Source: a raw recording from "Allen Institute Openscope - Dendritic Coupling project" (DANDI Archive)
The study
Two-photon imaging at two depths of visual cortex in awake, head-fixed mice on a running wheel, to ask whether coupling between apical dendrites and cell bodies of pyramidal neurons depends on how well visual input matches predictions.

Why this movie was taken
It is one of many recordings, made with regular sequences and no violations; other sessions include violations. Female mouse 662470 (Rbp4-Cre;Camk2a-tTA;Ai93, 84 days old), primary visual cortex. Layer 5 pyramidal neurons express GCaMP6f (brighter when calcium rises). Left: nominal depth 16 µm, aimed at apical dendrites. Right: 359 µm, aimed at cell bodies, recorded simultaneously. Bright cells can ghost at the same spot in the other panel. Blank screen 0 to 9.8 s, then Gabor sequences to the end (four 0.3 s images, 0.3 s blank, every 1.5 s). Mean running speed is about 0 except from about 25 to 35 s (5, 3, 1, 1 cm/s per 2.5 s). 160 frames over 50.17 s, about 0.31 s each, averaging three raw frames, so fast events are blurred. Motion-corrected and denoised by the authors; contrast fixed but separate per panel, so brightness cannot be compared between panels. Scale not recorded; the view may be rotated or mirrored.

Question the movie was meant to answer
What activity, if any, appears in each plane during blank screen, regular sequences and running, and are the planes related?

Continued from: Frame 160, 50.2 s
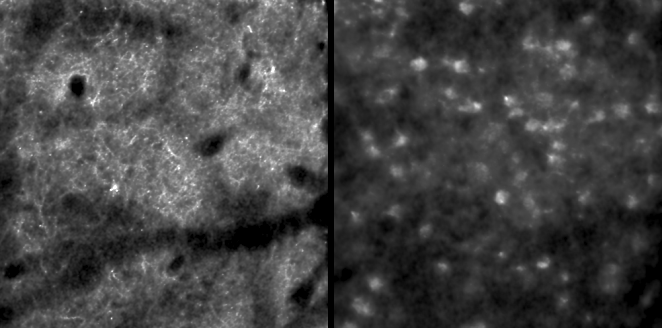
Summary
Layer 5 pyramidal neurons combine input to their cell bodies with feedback reaching their layer 1 tufts. In other work, back-propagating and dendritic calcium spikes link the two compartments. Here GCaMP6f showed mostly brief, cell-by-cell calcium events in both planes.

During the blank screen, somata flared one or two at a time from 0.9 s, and small groups of layer 1 segments lit at 6.9 and 8.5 s. This pattern continued once Gabors began. One edge soma stayed bright from about 19.6 to 31.6 s, probably through repeated spiking. From 24.0 to 26.8 s, four large multi-branch tuft events followed one another, starting just before running and fitting dendritic calcium spikes, back-propagating bursts or both. They cleared by about 27.5 s, leaving sparse somatic bursts while running slowed. Brief tuft events returned at 35.7, 37.9, 40.7, 42.0 and 49.5 s, among somatic bursts such as 39.8 s. No population-wide response appeared in either plane.

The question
The movie answers this partly. It clearly shows activity in both planes during blank (0.9, 8.5 s), Gabors and running. Somatic flares fell at varied sequence phases, including the blank, so regular stimulus locking is not evident. Many tuft events began 0.6 to 0.9 s into a sequence (10.4, 16.4, 24.0, 25.6, 42.0 s), but this lean is too weak to establish in one short clip.

The planes are related for some cells. Three candidate pairs go beyond one coincidence. A deep edge soma and the tuft beside the narrow vessel lit together at 19.9 and 26.8 s, in similar proportion. A lower-edge soma followed a tuft at 40.7 and 42.0 s. Layer 1 segments near the round vessel stayed bright for about as long as the long-active soma. Two others coincided once (25.6, 26.2 s). Yet tufts also light without a visible somatic partner (24.0, 35.7, 37.9 s), and somata without tufts (29.0, 48.6 s). In sparsely labelled V1 neurons, almost all tuft transients also appeared nearer the soma, while tufts showed only about 60% as many transients as somata (PMC6974354). Unpaired tufts may therefore belong to unsampled cells. Trunks are unseen and sampling is coarse, so coupling in single cells is not proven. With no violations here, prediction dependence cannot be tested.

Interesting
1. One soma and its nearby processes stayed bright for about 12 s, through rest and into running, and a few layer 1 segments did the same. This could be persistent firing or abnormal calcium handling in one cell. I am confident of the duration, not the cause. Targeted electrical recording and repeat imaging would separate them.

2. Several different tuft groups fired within about 3 s around running onset, but not through the rest of the bout. A transient arousal signal could raise tuft excitability. I have low confidence: another recording of this mouse had large tuft events with no running, and a third had its cluster a few seconds after its fastest running. Many running bouts with pupil tracking, then blocking neuromodulatory receptors locally, would test it.

3. The same tufts fire repeatedly. One branch layout lit at 40.7 and 42.0 s, and again in this mouse's session a day later; another lit at 19.9 and 26.8 s. I am confident of the recurrence and fairly confident that a soma joins each time within this movie. Sparse labelling with traced trunks and faster two-plane imaging could show whether tuft or soma leads.

